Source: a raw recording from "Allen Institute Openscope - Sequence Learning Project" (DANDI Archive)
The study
Head-fixed mice on a running wheel passively watched three 2 s natural movie clips (A, B, C) while four visual cortical areas were imaged at two depths each, before, during and after training on the fixed sequence A-B-C. It asks whether cortical neurons come to predict a learned sequence.

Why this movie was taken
One excerpt of many, not chosen for its content, so it may be uneventful. Awake male mouse 680787 (100 days, Cux2-CreERT2;Camk2a-tTA;Ai93), primary visual cortex, 159 µm deep, 60 min into a training session, in the random-order block after 500 A-B-C repeats. GCaMP6f in upper-layer excitatory neurons brightens with firing. Left: fluorescence. Right: dF/F against each pixel's clip median, 0 to +34%; flickering speckle is noise. 142 frames, 0 to 59.26 s, about 0.42 s apart, 4 raw frames averaged each; 1.21 µm per pixel; motion-corrected, smoothed. Brief transients are blurred; steady brightness vanishes on the right. Onsets (s): A -1.2, 6.8, 12.8, 14.8, 24.8, 28.8, 34.8, 46.8; B 4.8, 8.8, 16.8, 18.8, 30.8, 38.8, 48.8, 50.8, 56.8; C 2.8, 10.8, 20.8, 26.8, 36.8, 42.8, 52.8, 54.8, 58.8; grey 0.8, 22.8, 32.8, 40.8, 44.8. Mean running 1-4 cm/s during 9-18 s, otherwise about 0.

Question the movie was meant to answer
Which cells change brightness, when, and does this relate to clips, grey screen or running?

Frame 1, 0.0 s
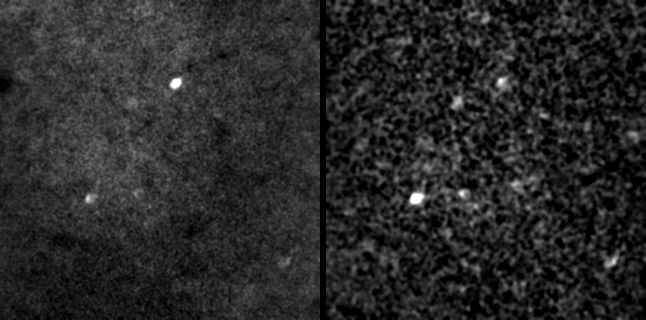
These are layer 2/3 excitatory neurons of primary visual cortex, sitting in a dim haze of GCaMP6f-filled dendrites and axons; the dark gaps are probably blood vessels. Each spike opens voltage-gated calcium channels, and the calcium that enters binds GCaMP6f and brightens the cell body for several hundred milliseconds, long after the spike itself. These neurons receive visual drive from layer 4 as well as recurrent, feedback and neuromodulatory input, so an image, an expectation or running could each change their firing. In other recordings, upper-layer firing is sparse because inhibition is strong and each cell is selective. Shuffling the clips after 500 A-B-C repeats tests whether a cell follows the clip itself or its learned place in the order.

The mouse is still and about 1.2 s into clip A. Only a handful of cells are active: one toward the lower left is far above its own median, so it has probably just fired a burst, while its neighbour, two cells above them and one at the lower right are more weakly raised. The brightest soma is only modestly above its median, so it is bright for much of the clip, through either sustained firing or high indicator content. One frame cannot tie any of this to clip A.

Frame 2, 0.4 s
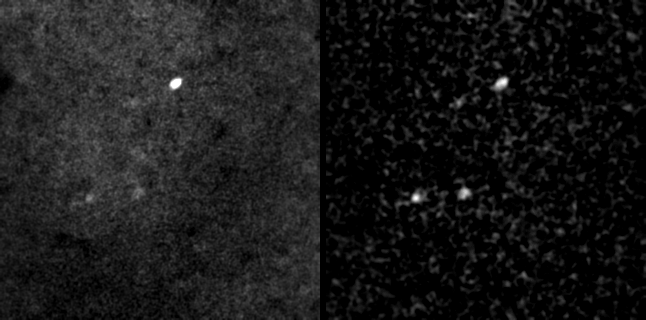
The active cells are now going separate ways while the mouse stays still and clip A continues, so they are not following one shared drive. The lower-left cell has lost much of its GCaMP6f signal in 0.4 s, about as fast as calcium is pumped out and the indicator releases it. Its burst has therefore probably ended, with any remaining spikes too few to hold the signal up. The lower-right cell has sunk back into the noise. Meanwhile, the neighbour of the lower-left cell and the brightest soma have both risen further above their medians, so calcium is still entering them. For the brightest soma, that means high indicator content cannot be the whole explanation: it is also firing.

The haze between cells has dimmed slightly across the field. Axons and dendrites may be less active together, but a small frame-wide change in detected light would look the same. Different moments of clip A could drive different cells, though spontaneous firing fits equally well until A repeats.

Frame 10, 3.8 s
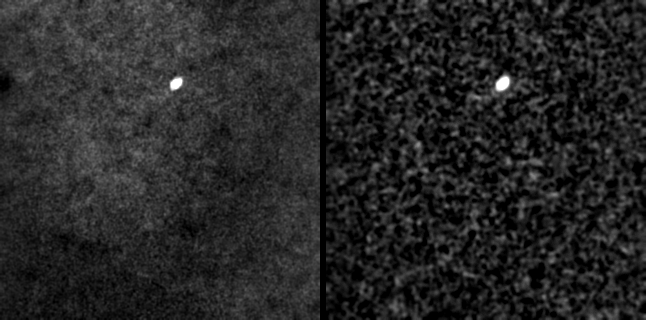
The brightest neuron fires its strongest burst so far during the grey screen, not during clip A. Its soma is steady as A ends, then by 1.3 s, about 0.5 s into grey, its signal far exceeds the display limit, while a process reaching roughly 45 µm from the soma lights up. This is probably a dendrite, where back-propagating spikes open calcium channels; it is already weaker at 1.7 s and gone by 2.1 s while the soma stays bright, fitting the faster calcium clearance of thin processes. The soma remains high 1 s into clip C, so some firing probably continues, though slow decay of a very large transient is possible.

The two earlier lower-left cells fall silent by about grey onset. Two others flare briefly late in the grey, one left of centre from 2.1 s and one at the lower left at 2.5 s, and are quiet by 3.4 s. With the mouse still, these could be spontaneous, delayed offset responses or anticipation; one grey period cannot separate them.

After C starts, the haze rises across the field without new active somata. Visually driven axons and dendrites could do this, but so could screen light or slight focus drift.

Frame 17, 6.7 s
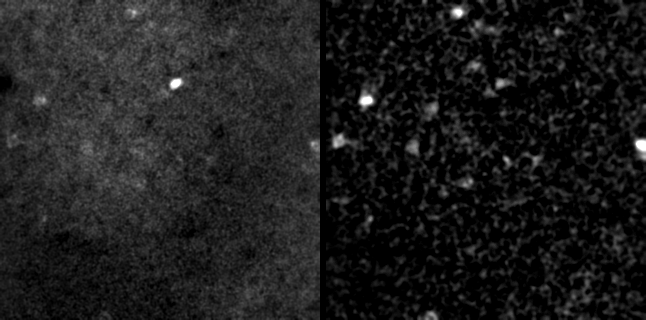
The brightest neuron's long active spell ends during clip B. Its signal spreads slightly wider above the display limit at 4.2 s than at 3.8 s, so slow decay alone is unlikely and some firing probably continued through C. It remains high just after B starts, then is only weakly above its median by 5.5 s, as expected when calcium clearance outpaces new spikes.

Meanwhile, small, changing groups of other neurons take turns: one flares late in C, and an upper-left cell fires just before B and fades through 5.5 s. The strongest new burst comes from a neighbour of the brightest soma, about 45% above its median from 5.5 to 5.9 s, joined by an upper cell at 5.9 s. As that upper cell fades, the cell beside it strengthens. By 6.7 s, 1.9 s into B and just before A, another set is active, including cells at the upper left and at the right edge. With the mouse still, running cannot explain this turnover; selectivity for different movie moments, anticipation or spontaneous firing could.

The haze falls after C and then fluctuates within B. Changing movie content could drive that, but so could movement, and one showing of each clip cannot decide.

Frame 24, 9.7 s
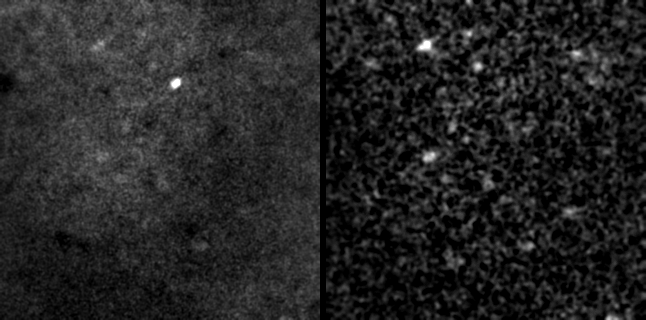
The first repeat of clip A brings back the lower-left pair at the same moment in the clip, the first sign that A itself drives cells here. At 8.0 s, 1.2 s into A, the left cell is about 28% above its median and its partner weakly raised, in the same places as at 0.0 s; both had been near baseline since grey began. By 8.4 s the left cell has halved and its partner is lost, as expected when a burst ends and calcium is cleared. In other recordings, V1 cells answer natural movies with sparse, well-timed episodes of varying strength (PMC8397750). One repeat could still be chance. The brightest neuron, raised in the first A, now stays only weakly above its median, so it does not share this timing.

Early in this A the neurons active before it fade, while a left-central cell and two right-side cells flare at 7.1 s. At 8.8 s, a central-left neuron bursts past the display limit, then decays. That is very early for a response to B, so late A, anticipation or spontaneous firing remain possible. The right-edge cell is raised at 6.7 and 8.8 s, both near clip changes, but two coincidences are weak evidence.

By 9.7 s the haze has risen and an upper cell flares. Running has begun, which in other work can raise V1 activity, but B or brain movement could contribute.

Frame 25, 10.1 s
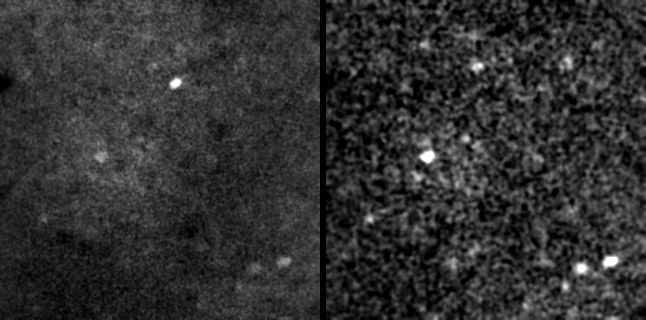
Two lower-right neurons, just under 40 µm apart, fire almost together about 1.3 s into B. At 9.7 s both were lost in the noise; now both exceed the display limit and stand out as distinct somata in raw fluorescence. A jump this fast fits bursts opening calcium channels. Shared input or a direct connection could synchronise them, but one coincidence cannot show it. The central-left neuron also climbs, while the upper cell that flared at 9.7 s fades, so the change is not one common drive. The brightest neuron stays near its median: neither B nor running is exciting it strongly.

The haze rises further, fitting more axonal and dendritic activity during running, although a small shift in focus could contribute. An upper cell near the brightest neuron is raised in the same place as 1.5 s into the previous B, which hints at a B-locked response. The close neighbour that fired most strongly early in that B is silent now, however, so most of the earlier group does not return. Running also accompanies this B, so later repeats must decide.

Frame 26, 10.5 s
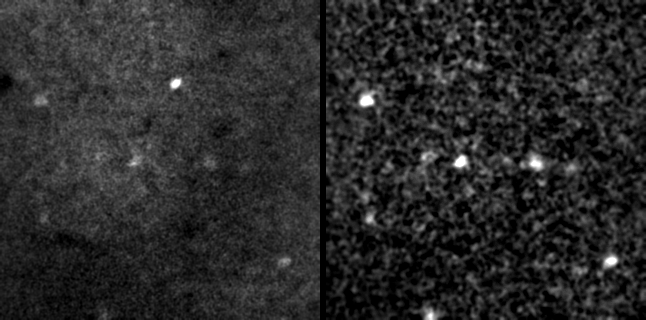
An upper-left neuron fires at the same late moment in two showings of clip B, which makes late-B drive a real possibility. At 10.5 s, 1.7 s into B, it jumps to about 34% above its median in the same place, and by the same amount, as at 6.7 s, 1.9 s into the previous B. The mouse was still then and is running now, so running is not required. A followed that B and C follows this one, so anticipation of one particular clip is a poorer fit, though two coincidences could be chance.

Three other neurons also emerge within 0.4 s, two across the centre and one at the lower edge, while the central-left neuron falls sharply and the upper cells fade. The lower-right pair separates: one stays high while its partner drops close to the noise. Their near-synchrony was therefore brief, which favours a passing shared input or chance over sustained coupled firing. A fall to about a third in 0.4 s is within the range of GCaMP6f clearance once spikes stop.

The haze falls slightly although running continues, so it does not simply track locomotion.

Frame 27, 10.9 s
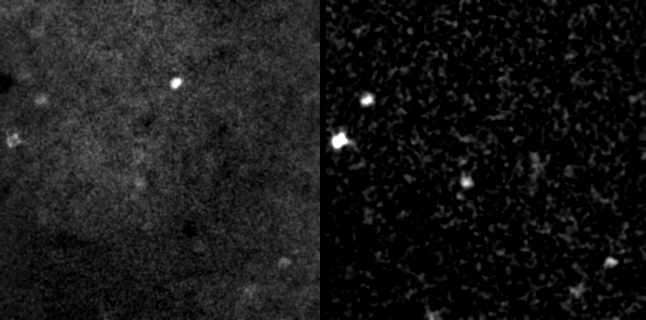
A neuron at the left edge fires a strong burst as clip B gives way to C. At 10.5 s it was lost in the noise; now it is far above the display limit, and its soma stands out as a rough ring, as expected when GCaMP6f fills the cytoplasm but is kept out of the nucleus. A short process beside it is also raised, probably a proximal dendrite. C began only about 0.1 s ago, so late-B drive, anticipation, running or spontaneous firing fits at least as well as a response to C, although frame averaging blurs the timing. The same cell was more weakly raised late in the previous B.

The upper-left cell that fired late in both Bs declines only slightly, so it is probably still firing as B ends. The lower-right cell falls by about a third, and both central cells collapse as another just below one of them rises. The lower-right cell's former partner stays silent; the faint spot nearby is a different cell, so nothing here suggests that the partner's loss was a focus effect. The haze falls sharply across the field, from weaker neuropil activity or slight axial movement during running.

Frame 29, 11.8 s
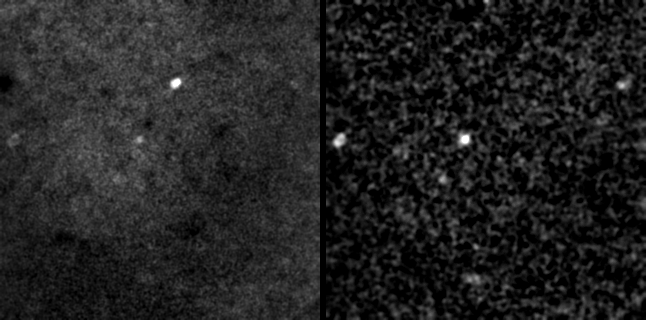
The left-edge neuron's burst lasts into early clip C, then subsides as a central neuron starts to fire. Its soma climbs further, to about 53% above its median at 11.3 s with the adjoining process still raised, so spikes probably continued after C began. By 11.8 s the process has faded and the soma is only moderately raised, as expected when calcium clears fastest from thin processes. The central neuron is faint at 11.3 s and above the display limit by 11.8 s, 1 s into C. At that moment in the previous C no new soma had lit, so a fixed response to C is not supported.

The upper-left, central and lower-right cells active at 10.9 s are all lost or nearly so by 11.3 s. The upper-left cell falls to about an eighth of its signal in 0.4 s, which GCaMP6f can do when firing simply stops, so their joint loss fits the end of B and needs no focus shift.

The haze then rises, as it did about 1 s into the first C, when the mouse was still. That hints at C-driven neuropil activity, but focus drift remains possible.

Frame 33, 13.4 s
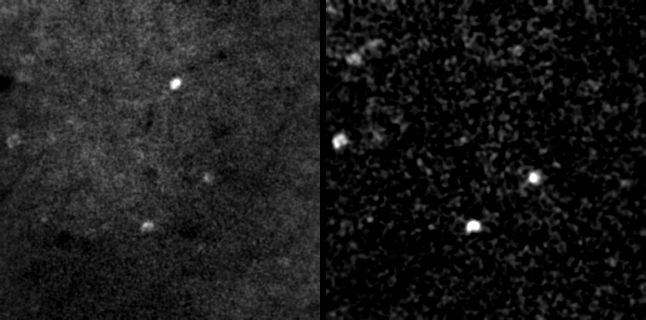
Firing keeps passing between small groups of neurons as clip C gives way to A and the mouse runs. The central neuron fades as one below it bursts at 12.2 s; that cell is lost by 12.6 s, when a cell right of centre and one at the right edge flare just before A. The right-edge cell is the one raised near two earlier clip changes, which keeps that weak hint alive. A lower-central neuron then exceeds the display limit by 13.0 s, about 0.2 s into A, and stays there at 13.4 s, so it probably keeps firing. In other work V1 responds within about 0.1 s, so A could drive it, but this cell was silent early in the previous A, when a right-side cell fired instead. Running or an unrelated burst could explain the difference.

The right-of-centre cell dims and returns within 0.8 s, so it has probably fired two bursts. The left-edge cell climbs again from near baseline at 13.0 s while the lower-right cells weaken, which fits renewed firing; slight axial brain movement during running could add to either change. The brightest neuron stays near its median.

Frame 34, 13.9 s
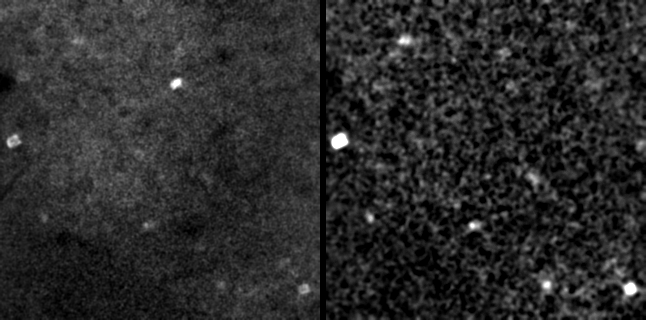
The active set turns over again about 1.1 s into clip A while the mouse runs. The left-edge neuron, only moderately raised at 13.4 s, now reaches its highest signal so far, about 70% above its median, with its soma clear in raw fluorescence, so it has probably fired a fresh burst. Two lower-right neurons emerge from the noise, the corner one most strongly, and an upper-left cell brightens. Meanwhile the right-of-centre and lower-central cells fall to less than half, as expected if their firing has stopped and calcium is being cleared.

The left-edge cell strengthens as the haze rises, whereas its earlier appearances came with haze drops, so changing focus is a poor explanation for its signal. The corner cell was faintly raised 1.2 s into the previous A, so A may influence it, though running and chance remain alternatives. The lower-left pair that fired 1.2 s into both earlier As is still quiet; the weak lower-left spot lies about 60 µm from its left cell. The haze, however, is high near this moment for the third A in a row.

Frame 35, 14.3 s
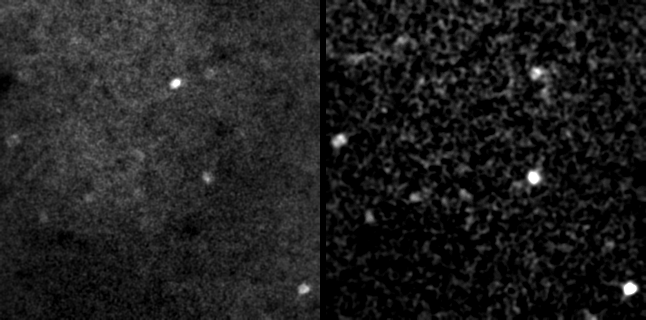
The lower-left pair rises again 1.5 s into clip A, so both its cells have now been raised late in all three showings. Each is only about 12 to 13% above its median here, against 28 to 48% for the left cell before, but in the same two places. The first two showings came with the mouse still and this one during running, so the timing follows the clip while the strength varies, as in other recordings of movie responses (PMC8397750).

Around the pair, other neurons change independently. The right-of-centre neuron fires a fresh burst, rising from weakly raised to about 50% above its median, and an upper-right cell emerges. The corner cell climbs further, so it is probably still firing. The left-edge neuron falls to moderately raised, and the lower-central cell and the inner lower-right cell vanish, which clearance after a burst can explain.

The haze drops between about 1.1 and 1.5 s into A, as it did near the same point in both earlier As. That favours A-driven activity in axons and dendrites over random focus movement, though movement during running could add to it.

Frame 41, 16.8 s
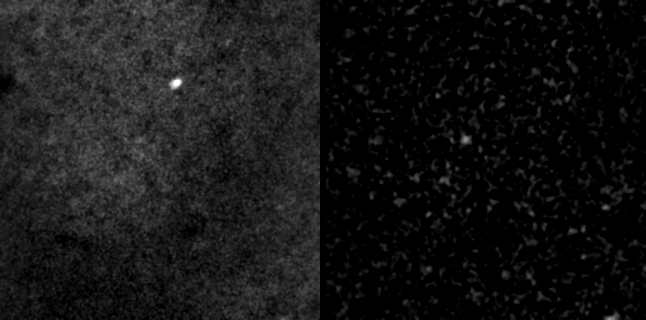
The lower-left pair fires once more late in clip A, and it does so in back-to-back showings, so A drives it repeatedly within a few seconds. In this second A the left cell reaches about 37% above its median at 1.2 s and its partner peaks at 1.6 s. The upper-right cell seen 1.5 s into the last A returns at 1.6 s, and the left-central and lower-right cells raised 0.3 s in were also raised 0.3 s into the A at 6.8 s. Different moments of A therefore seem to recruit different cells. A can follow B, C or A itself here, so the pair does not depend on a particular preceding clip.

Other cells do not follow A: the left-edge and corner cells stay quiet, and the right-of-centre neuron stays high across the clip boundary until 15.6 s, then vanishes by 16.0 s. A central neuron bursts at 15.6 s and fades until 16.8 s as calcium is cleared.

The haze rises early in A, dips, rises at 1.2 s and falls again, the same course as before, so A-driven neuropil probably contributes. As B begins nearly all somata are quiet although running continues, so running alone does not sustain firing here.

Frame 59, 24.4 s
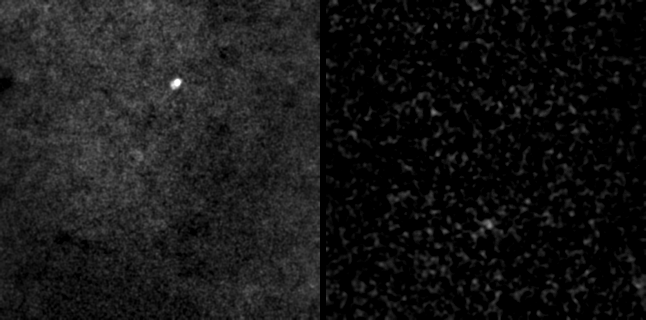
The grey screen returns without re-exciting the brightest neuron, so its long burst in the first grey was probably not an offset response to the screen change. It stays near its median 0.3 s and 1.6 s into this grey, whereas at 1.2 s into the first its signal was still high.

Running stops near 18 s, and sparse firing continues with single cells taking turns. The upper-left cell that fired late in two earlier Bs is only faintly raised 1.6 s into this first B and not clearly in the next, so any late-B drive is unreliable. Two lower-right spots 1.3 s into B lie well away from the pair that fired at that time before. A cell right of centre flares about 0.5 s into the next B, and the left-central cell active 1.3 s into an earlier B is weakly raised 1.4 s into this one. A lower-central cell is raised 1.1 s into C, then again late in grey, so its firing does not require C.

A neuron at the right edge begins to rise in the last 0.5 s of C and is bright across the change to grey, too early for a clear grey response. It lies about 30 µm from the right-edge cell seen near earlier clip changes. The haze is low as grey begins and rises within it, with the mouse still.

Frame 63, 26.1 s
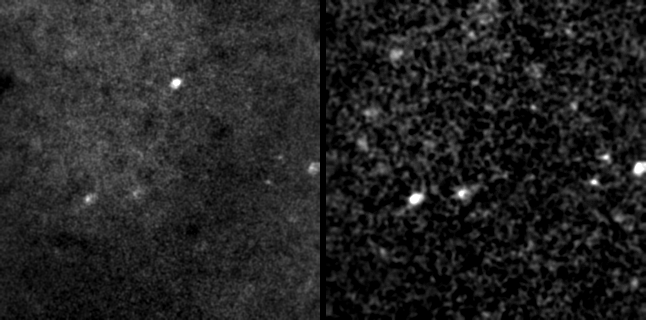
The lower-left pair fires together again about 1.3 s into clip A, now with the mouse still and grey before it, so its response to A needs neither running nor a preceding clip. Both somata jump from the noise within one frame, to about 42% and 25% above their medians, in the same places as in all four earlier showings. A feature of A at that moment probably drives them, directly or through shared input.

Other activity joins them. Two compact spots on the right light up; they also glowed faintly when the right-edge neuron was bright at 22.7 s, so they may be its dendrites. Several upper-left cells rise weakly with the haze, which again peaks near this point of A, as visually driven neuropil would; slight focus movement could add to the faint, widespread part.

The right-edge neuron climbs in steps from 25.2 s to beyond the display limit, suggesting accumulating spikes. The lower-right edge cell peaks at A onset but was already faintly raised in grey, so A probably did not start its burst. The brightest neuron stays near its median.

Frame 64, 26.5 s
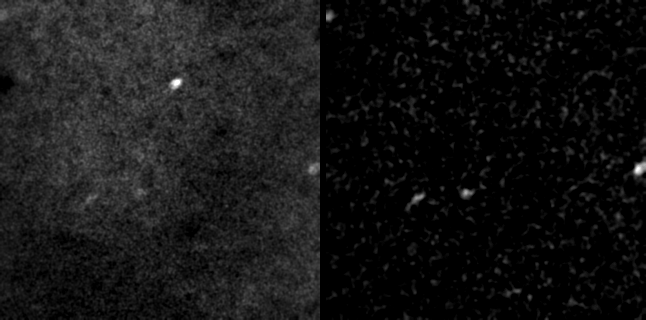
The group that lit up together is breaking apart 1.7 s into clip A, while the right-edge neuron stays above the display limit, so it has probably kept firing. The lower-left pair falls to roughly a third and a half of its peak, which fits a brief A-driven burst that has ended, with calcium now being cleared from GCaMP6f. The left cell fades faster than its partner, as it did in the first A. The compact spots on the right and the weak upper-left cells disappear within the same 0.4 s. If the spots are dendrites, rapid clearance from thin processes could account for their loss.

The haze drops at the same point, as it has late in every A so far. Because it does so whether the mouse runs or rests, A-driven neuropil activity is a better explanation than random focus movement, although a small focus contribution cannot be excluded.

A cell at the upper-left corner emerges 0.3 s before C, too early to be a response to C; late-A drive, anticipation or spontaneous firing could explain it.

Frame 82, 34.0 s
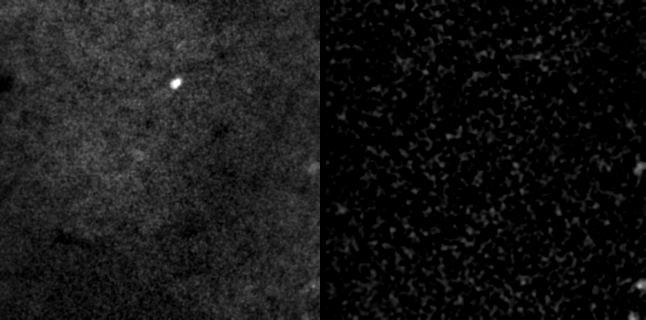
The lower-left pair responds to clip A for the sixth showing in six, making it a convincing A-locked pair. At 30.3 s, 1.5 s into A, the right cell is about 16% and the left about 10% above its median, weaker than last time although the mouse is still in both. C now precedes A instead of grey, so what comes before does not set the timing. The upper-right cell joins, as it did 1.5 to 1.6 s into two earlier As, and the upper-left corner cell fires 1.9 s in, near the time it emerged in the last A. A left-side cell also appears.

Other firing is less orderly. Two upper cells burst 0.5 s into C, then a neighbour of the brightest soma. In the following B the corner cell that fired during an earlier A is bright at 1.1 s, and a lower-left cell below the pair bursts at 1.6 s.

The right-edge neuron starts rising about 1.6 s into B, before grey, and peaks just after grey onset, so grey did not start it; it then fades slowly. By 1.2 s into grey, two lower-right edge cells are active, one of them also raised in the last grey, so ongoing, grey-linked or anticipatory firing remain possible.

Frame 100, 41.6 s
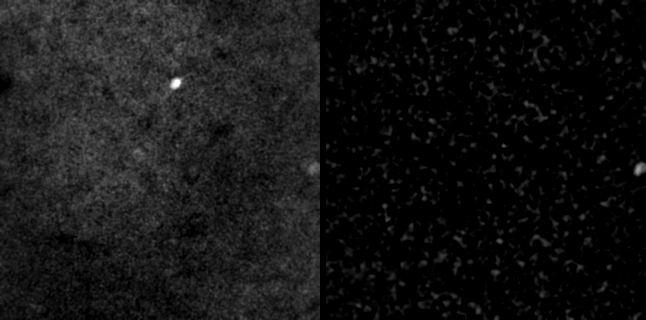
The lower-left pair fires again late in clip A, led this time by its right cell. At 36.2 s, 1.3 s into A, that cell reaches about 35% above its median, its strongest so far, and the left about 15%; the right is still raised at 1.8 s. The timing is therefore stable while the balance between the two cells varies from showing to showing, which is easier to explain by shared A-driven input with variable gain than by one cell simply driving the other.

The right-edge neuron, raised since late in the previous B, stays weakly to moderately active through A, C and B and is about 20% above its median across the next grey onset. Because the firing began long before this grey and spans every clip, it looks like a long bout rather than a response to grey.

Other neurons take turns while the mouse stays still. A lower-central cell rises 0.5 s into A, a top-edge cell bursts past the display limit 1.0 s into C, and a left-side cell flares early in B. Four scattered cells are raised together 1.5 s into B; all are lost by 41.6 s. The haze rises with that group, so shared input or slight focus movement could contribute. The brightest neuron again stays near its median in grey.

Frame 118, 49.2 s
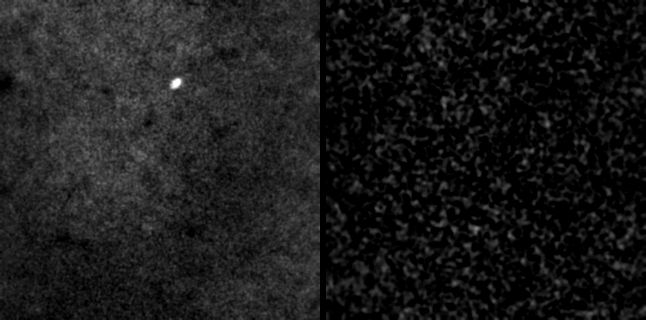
A left-of-centre neuron fires in both of the latest grey screens, hinting that grey or its approaching end excites it. It is weakly raised 1.2 s into the first, then climbs from 1.0 s into the second to about 45% above its median at 46.7 s, just before A. It lies where a cell flared 1.3 s into the opening grey, but it was silent in the grey at 22.8 s and at most faint in the next. Three greys of five is suggestive; grey drive, anticipation and spontaneous firing remain open.

The right-edge neuron's firing no longer looks tied to grey. It peaks 0.5 to 0.9 s into C, then declines through the next grey. Long, self-paced bouts fit better.

Late in that grey the brightest neuron also leaves its median, its largest rise since the opening seconds, with a cell above the left-of-centre one. Then 0.3 s into A a scattered group is active, including an upper-left cell that was also raised early in two previous As and a lower-right cell that fires in several clips.

The lower-left pair responds weakly, about 7 to 8% above median 1.1 s into A, so even its weakest showing keeps the timing. No soma stands out 0.4 s into B.

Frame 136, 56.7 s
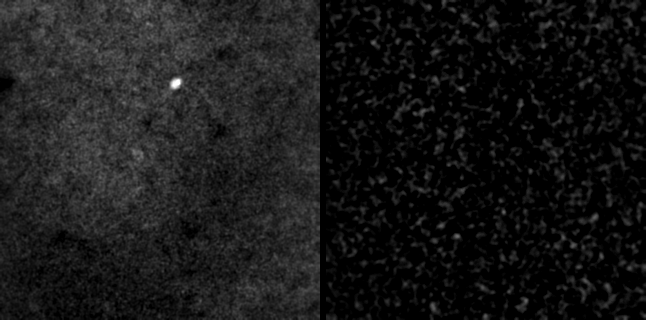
Firing during two back-to-back showings of clip B runs through several scattered neurons with the mouse still, then falls away in the two Cs that follow. At 50.4 s, 1.6 s into the first B, one soma at the upper left, one at the upper right and one near the lower-right edge are strongly raised; the last is the cell that fired 1.3 to 1.7 s into an earlier B, but it has also fired in A and C.

That group is silent by 51.3 s, when a lower-central neuron bursts 0.5 s into the second B. It is the cell that fired early in an A during running, so neither A nor running is required. A left-of-centre soma follows at 0.9 s. At 52.5 s, 1.7 s into B, the upper-left cell that fired late in two of the first Bs is raised again in the same place. This strengthens the case that late B drives it, though it was faint or silent in most Bs between.

Across the two Cs only weak, different cells appear, so population firing is sparse and not held up by continuous visual input. The haze is lowest at 53.0 s, just as C begins, so neuropil activity or focus has changed. Just before the next B no soma stands out, and the brightest neuron remains near its median.

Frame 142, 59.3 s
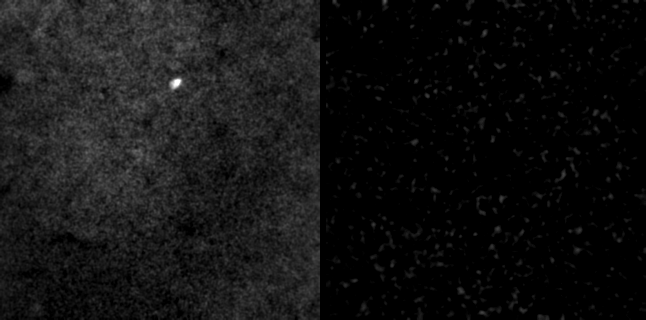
One lower-left neuron fires a burst late in clip B while the mouse is still, at the same moment as in an earlier B. Its soma is weakly raised 1.2 s into B, then about 25% above its median at 1.6 s; it also reached about 29% 1.6 s into the B at 30.8 s, in the same place. It brightens as the haze falls, so a field-wide light change cannot explain it, and its loss by 58.8 s fits calcium clearance after a short burst. It stayed quiet or nearly so in the other Bs, so late B drives it unreliably or the match is chance. The upper-left late-B cell is silent this time.

A cell to the left is then faintly raised, and lower-right patches glow only weakly at 58.0 to 58.4 s. At 0.5 s into C nearly every soma is quiet, including the brightest neuron.

Over this minute firing is sparse and shifting, but not unstructured. The lower-left pair rose late in every clip A, whether the mouse ran or rested and whatever came before, while a few cells show weaker ties to late B or to grey. Most other neurons fired too rarely to be assigned.

